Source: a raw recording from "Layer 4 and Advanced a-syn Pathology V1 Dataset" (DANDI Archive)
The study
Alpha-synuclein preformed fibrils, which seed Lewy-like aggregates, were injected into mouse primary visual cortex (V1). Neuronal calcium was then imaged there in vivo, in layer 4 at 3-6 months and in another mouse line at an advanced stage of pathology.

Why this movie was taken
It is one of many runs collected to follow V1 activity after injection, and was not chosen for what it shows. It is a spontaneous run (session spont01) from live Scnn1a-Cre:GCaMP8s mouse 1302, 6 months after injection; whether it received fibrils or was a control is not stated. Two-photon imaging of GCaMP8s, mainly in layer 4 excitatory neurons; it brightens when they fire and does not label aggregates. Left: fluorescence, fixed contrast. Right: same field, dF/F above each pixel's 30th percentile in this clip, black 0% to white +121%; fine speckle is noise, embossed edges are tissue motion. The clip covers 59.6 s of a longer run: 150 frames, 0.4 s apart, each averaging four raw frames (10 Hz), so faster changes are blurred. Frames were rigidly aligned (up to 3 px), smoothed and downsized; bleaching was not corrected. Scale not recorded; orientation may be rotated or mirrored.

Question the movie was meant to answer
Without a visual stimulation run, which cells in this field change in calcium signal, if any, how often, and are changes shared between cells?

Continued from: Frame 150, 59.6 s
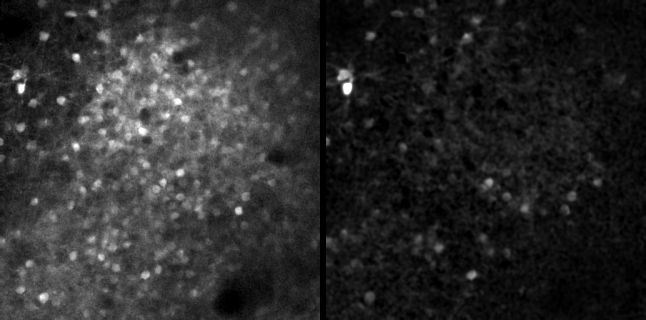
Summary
These are mainly layer 4 excitatory neurons of mouse V1, which receive thalamic input and share it through recurrent connections. When they spike, calcium enters and GCaMP8s brightens, then dims as calcium is cleared. Over the minute, activity passed between partly overlapping sets of neurons while most somata stayed near baseline. About 30 somata were active together at 2-4 s. A distant neuron became strongly active by 16.0 s and stayed raised until about 30 s, and a dense-area neuron fired three separate bouts (about 9-13, 24-30 and 49-54 s). Looser group episodes began near 17.6, 33 and 49 s, but their members faded at different times, and a near-silent lull lay between them at 35-37 s. Two adjacent edge neurons ended the clip with strong bursts, one about 0.8 s after the other.

Neuropil signal also swung up or down by 10-20% across the field, often within 0.4-0.8 s, notably at 14.4, 28.8-29.6, 35 and 47-48 s. Somata stayed in focus and quiet ones kept most of their contrast, so diffuse dendritic and axonal activity is the likelier main cause. Real motion smears or displaces some frames, clearest at 32.8, 37.2 and 44.4 s.

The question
Largely answered for this minute. Of about 340 detectable somata, some 120-130 rose at least 30% above baseline for 0.8 s or longer once local neuropil was subtracted, and nearly 70 passed 50%. About half of the active cells did so once, a quarter twice and a quarter three times or more; a typical bout lasted about 2 s and the longest about 17 s. The counts depend on these thresholds, and this baseline hides continuously active cells. Sharing is real but limited: at most about a tenth of somata are active at once, and onsets bunch near 17.6, 33 and 49 s slightly more than randomly shifted traces would, the 33 s excess being lost with a stricter threshold. Onsets and durations otherwise differ, even between neighbours. Neuropil is shared by the whole field. Leftover neuropil signal, motion, 0.4 s averaging and the short clip leave finer synchrony unresolved.

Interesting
1. Some neurons hold calcium high for many seconds, such as the distant soma bright from 16 to about 30 s. Sustained spiking is likely; slow calcium clearance is possible. I am confident of the duration, not the cause. Cell-attached recording during imaging would separate them, and comparing fibril-injected with control mice would test any link to pathology.

2. The two adjacent edge neurons follow each other without a fixed order: the upper is active from about 16 s and the lower from about 19 s, but at the end the lower leads (58.8 s) and the upper follows (59.6 s). They may share some input without being tightly coupled. Confidence is low with so few events; pairwise correlations over the full run against shuffled data, then paired recording or single-cell photostimulation, would test this.

3. Field-wide neuropil swings occur while most cell bodies stay quiet. GCaMP8 indicators report strong neuropil signals (PMC10060165), and such signals are coherent across V1 layer 2/3 (PMC5519560), so shared input is plausible; sideways tissue motion accompanies some swings, so movement or arousal could drive both. I am fairly confident that focus is not the main cause, and unsure what is. A calcium-insensitive structural label with running and pupil tracking would distinguish them.

